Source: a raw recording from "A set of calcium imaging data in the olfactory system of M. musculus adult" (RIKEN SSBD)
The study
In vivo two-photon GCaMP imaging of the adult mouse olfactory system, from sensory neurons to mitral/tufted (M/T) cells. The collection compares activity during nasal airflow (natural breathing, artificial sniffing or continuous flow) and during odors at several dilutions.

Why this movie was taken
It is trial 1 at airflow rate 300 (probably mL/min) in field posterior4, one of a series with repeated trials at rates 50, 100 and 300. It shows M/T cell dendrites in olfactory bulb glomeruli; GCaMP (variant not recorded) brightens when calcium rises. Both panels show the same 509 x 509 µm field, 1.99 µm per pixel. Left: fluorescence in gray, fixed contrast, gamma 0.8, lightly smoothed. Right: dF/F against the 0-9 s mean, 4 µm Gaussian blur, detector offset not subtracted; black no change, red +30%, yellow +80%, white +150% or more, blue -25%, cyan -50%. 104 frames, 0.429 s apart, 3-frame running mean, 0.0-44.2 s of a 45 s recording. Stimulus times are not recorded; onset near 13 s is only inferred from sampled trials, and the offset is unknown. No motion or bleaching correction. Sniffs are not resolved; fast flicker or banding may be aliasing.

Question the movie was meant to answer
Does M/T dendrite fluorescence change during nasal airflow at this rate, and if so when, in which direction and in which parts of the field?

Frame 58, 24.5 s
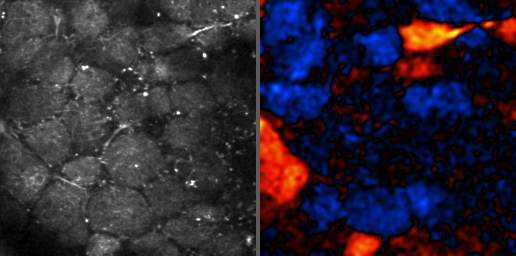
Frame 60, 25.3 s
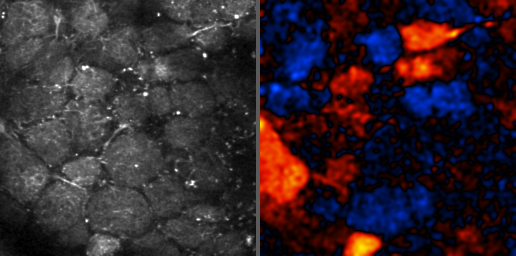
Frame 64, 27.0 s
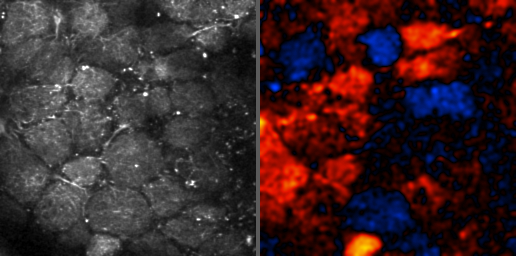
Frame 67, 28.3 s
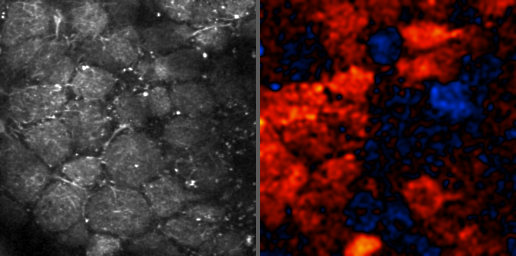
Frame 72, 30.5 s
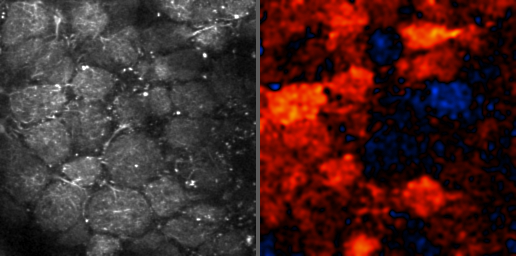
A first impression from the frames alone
Two glomeruli respond to the probable end of airflow, and each lies beside one of the strongest sustained airflow responders. Frames: neither tuft shows a clear whole-glomerulus rise at 13.3-14.6 s, yet both switch on around 23.6-24.5 s, the bottom-edge one reaching about +70% near 26.2 s. They begin as the adjacent leftmost lower-right tuft collapses and the adjacent upper-right tuft starts falling faster. The timing repeats across trials according to earlier notes. Neither was deeply below baseline during flow, so calcium offers little evidence that they were strongly inhibited. Inference: either neighbour-to-neighbour inhibition is released and rebounds, or their receptor neurons respond to flow ending or to the pressure change. Off responses are known for odors; a pair arranged as on/off neighbours for airflow would be worth mapping.

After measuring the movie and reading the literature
Two glomeruli brighten when nasal airflow probably stops
In one patch of a mouse's smell centre, two clusters of nerve-cell branches stay quiet or slightly dim while air blows through the nose and brighten when the flow apparently stops, in six of six recordings at three flow rates; for one of the two, an active neighbour falling silent cannot be the trigger, while for the other that is still possible.

Flow end times, varied flow durations and receptor-axon images are missing, so the offset itself and its cause are inferred.

What is seen is solid. In this patch of olfactory bulb, most responding mitral/tufted glomeruli brighten near 13 s, when airflow probably starts. Two stay flat or slightly dim, then brighten near 24 s: the bottom-edge one to +108%, the one below the upper-right responder to +75%. This repeats in 6 of 6 movies: four at rate 300, one at 100, one at 50. It survives moving and resizing the measured area, and no comparable step occurs earlier. Drift and saturation are negligible; averaging could shift timing by about 0.4 s but not create it. The pair is the top of a graded set: 10-14 of 29 regions rise by more than 20%.

An external event at 23.5 s is supported by other glomeruli falling then, three at rate 300 and a different one at low rates. The left-edge responder barely changes, so this is not universal. A fixed delay from onset is not excluded.

Release from an inhibiting neighbour could be examined because the active neighbours change with flow rate. For the upper glomerulus the idea fails in 2 of 2 low-rate movies: its neighbour falls steeply early without any rebound, and at 24 s it rises although no adjacent glomerulus falls. For the bottom-edge glomerulus the named neighbour fails as sole trigger in the same two movies: it collapses by 19 s without a rebound and is silent when the rise comes. However, another adjacent glomerulus stays active and falls at that moment. In 6 of 6 movies some active neighbour falls as this one rises, and the rise is a third smaller where the falling neighbour is weaker. Neighbour release therefore remains possible there.

Across the field, step size is unrelated to distance from sustained responders, and the pairing could be chance (p=0.067 or 0.25). Published mapping found lateral inhibition sparse and spatially random (PMC6367436).

The cause may be receptor neurons sensing flow ending or resumed breathing, or rebound from field-wide inhibition; dendrite images cannot decide.

The nearest opened paper, PMC13066794, reports odor OFF ensembles in mitral/tufted glomeruli. What is left as new is airflow as the stimulus and, for one glomerulus, independence from adjacent activity. The probable source paper could not be read and may show it. I call this a new case of a known kind, from one field in one mouse.

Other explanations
(1) Release from adjacent active glomeruli. OFFu: about 0.12; no adjacent faller in 2 of 2 low-rate movies. OFFb: about 0.3; ONb or 'big' falls at the event in 6 of 6. For: OFFb's step is about 35% smaller at low rates, where the falling neighbour is the weaker one (r=-0.98 across six movies, in effect two groups, confounded with flow rate; OFFu r=-0.36). Against: a fall of 0.3 in 'big' goes with 65% of the rise that accompanies a fall of 1.5 in ONb. (2) Rebound from broad inhibition: many regions are below baseline in flow and rise afterwards; lower level in flow goes with larger step (Spearman -0.36, -0.71, -0.36, only the second significant, partly arithmetical because both share the flow level). Against: the largest steps come from only mildly suppressed glomeruli. About 0.3. (3) Receptor neurons responding to flow ending, pressure or air change, or resumed breathing: fits selectivity and a response at all three rates; untested. About 0.4. (4) Fixed delay of about 10.5 s from onset: not excluded, since duration seems constant; about 0.05. (5) Motion, focus, light spill or processing: under 0.02.

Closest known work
Nearest opened: PMC13066794 (passages read): M/T-dendrite glomerular imaging in Thy1-GCaMP6f mice; odor OFF ensembles nearly exclusive of ON ensembles, with rebound after suppression. Same: separate on and off glomeruli in M/T dendrites. Left as new: the stimulus is airflow, and the neighbour comparison across flow rates. PMC3578271 (passages read): OFF responses in juxtaglomerular neurons shown to follow odor duration, the test missing here; other cell class, odor. PMC6397952 (passages read): M/T cells signalling concentration decrements at constant flow. PMC13116878 (passages read): cites airflow responses in about 50% of receptor-axon glomeruli and about 80% in mitral dendrites; no off response in the passages read. PMC6367436 (passages read): lateral inhibition sparse and spatially random. PMC3027679 and PMC3398873 (abstract openings only): flow rate reshapes bulbar odor responses. None found reports airflow-offset glomeruli.

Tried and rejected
On/off adjacency over 25 non-sustained regions: step size is unrelated to distance from ONb/ONu (Spearman +0.25, p=0.23 at 300; -0.14 and +0.05 at 100 and 50) or from four sustained regions (-0.09, +0.02, -0.09). A random pair would match the pairing with p=0.067 (two strongest responders) or 0.25 (all four); responders were picked after seeing the data, and OFFu is not always second by step, so this is weak either way. Other direct neighbours (29, 16, 11, 36) show no rise at rate 300. Earlier statement that all sustained glomeruli fall at the event: wrong, withdrawn (left-edge region). Earlier statement that neighbour collapse is not necessary for OFFb: narrowed, because 'big' falls there. Processing: running mean, blur and gamma could shift timing by about 0.4 s or rescale amplitude, but could not create a rise of about 0.5-1.0 confined to a glomerulus in six movies; the traces come from the gray panel, and the field excerpt may hide neighbours below the bottom edge. Copies of one movie: residual noise correlation 0.0-0.3, none identical. Fixed delay versus offset: not separable.

